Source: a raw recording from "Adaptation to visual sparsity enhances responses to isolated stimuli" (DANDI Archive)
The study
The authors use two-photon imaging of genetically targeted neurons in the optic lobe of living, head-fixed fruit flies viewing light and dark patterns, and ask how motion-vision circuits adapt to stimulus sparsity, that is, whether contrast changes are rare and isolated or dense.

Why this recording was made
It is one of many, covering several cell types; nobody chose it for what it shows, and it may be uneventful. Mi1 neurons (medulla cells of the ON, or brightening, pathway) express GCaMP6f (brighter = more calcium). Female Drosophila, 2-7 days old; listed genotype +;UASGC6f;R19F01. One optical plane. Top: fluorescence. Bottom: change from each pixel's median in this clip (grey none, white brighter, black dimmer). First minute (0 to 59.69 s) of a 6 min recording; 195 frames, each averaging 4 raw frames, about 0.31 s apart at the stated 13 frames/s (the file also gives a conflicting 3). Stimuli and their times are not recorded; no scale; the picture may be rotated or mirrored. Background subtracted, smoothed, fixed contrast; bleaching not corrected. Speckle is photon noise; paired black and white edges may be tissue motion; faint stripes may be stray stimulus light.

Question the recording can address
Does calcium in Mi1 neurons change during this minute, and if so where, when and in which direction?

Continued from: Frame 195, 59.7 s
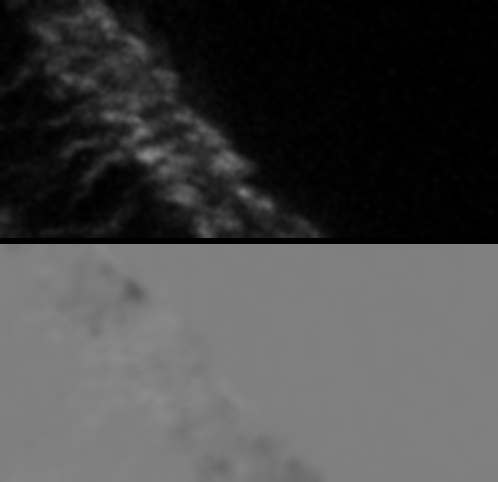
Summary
Mi1 cells carry brightening signals column by column through the fly medulla. From other work, brightening relieves L1's glutamatergic inhibition, so Mi1 depolarises, takes up calcium and drives T4. After a peak at 0.3 s, calcium here surged seven times from 4.3 to 16.6 s, about every 2 s. Each surge began along most of the band and lasted longest in an upper patch and often the lower arbors. From about 19 to 26 s a sustained elevation followed, mainly at the upper end and in a middle cluster.

Four larger surges then swept across the band: downward near 27 s, upward near 39 and 46 s, and downward near 56 s. The first two crossed in about 0.5 and 0.7 s, the last two in about 1.2 and 1.0 s. Each column's response lasted about 0.7-0.8 s at half height, and broad lows followed near 30, 41, 48 and 58 s. Edges moving in opposite directions across retinotopic columns probably caused the sweeps. Another fly's Mi1 cells show the same early rhythm and longer rises at roughly the same four times, which suggests a shared stimulus schedule, although that recording's dim background rises too.

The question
Yes: Mi1 calcium changes repeatedly, in both directions, throughout the band of arbors. The movie shows clearly that this happens, and where and when. Band-wide calcium averages about three times its median at 27.1 s and two and a half times at 39.4 s; at 47.1 s it remains raised only in the upper third; at 59.7 s most arbors are again near median. The ordered handovers at 45.2-47.1 s and 55.4-57.2 s, with neurites following in order, are the strongest evidence against bleaching or refocusing as the main cause. The tissue does shift briefly, most clearly at 26.5 s, so exact sizes are uncertain there, and the median is not rest. The movie cannot link responses to particular stimuli or test adaptation to sparsity.

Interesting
First, after each sweep calcium drops below median and below its level just before the sweep, and after the last one the low roughly follows the front downward. This could reflect darkening behind an edge, renewed L1 inhibition or reduced excitability. I am fairly sure of the lows, unsure of the cause. Voltage imaging of Mi1 with isolated bright and dark edges, with and without L1 output, would test it.

Second, the same columns respond in both orders, and the two slower sweeps, one each way, reach the same typical peak, about three times the median. This suggests that Mi1 reports local brightening with little direction preference, leaving direction to T4. A further Mi1 recording in this dataset, from another fly, also shows sweeps in both orders. I am moderately sure; edges of matched speed and contrast in opposite directions would test it.

Third, the patch across the neuropil brightens with several of the early surges and around all four sweeps, and may be another arbor layer of Mi1 cells sharing the signal. Confidence is moderate at best, because its largest rise, at 26.5 s, coincides with tissue movement. Sparse labelling, volumetric imaging and a calcium-insensitive red marker would show whether the layers respond together.

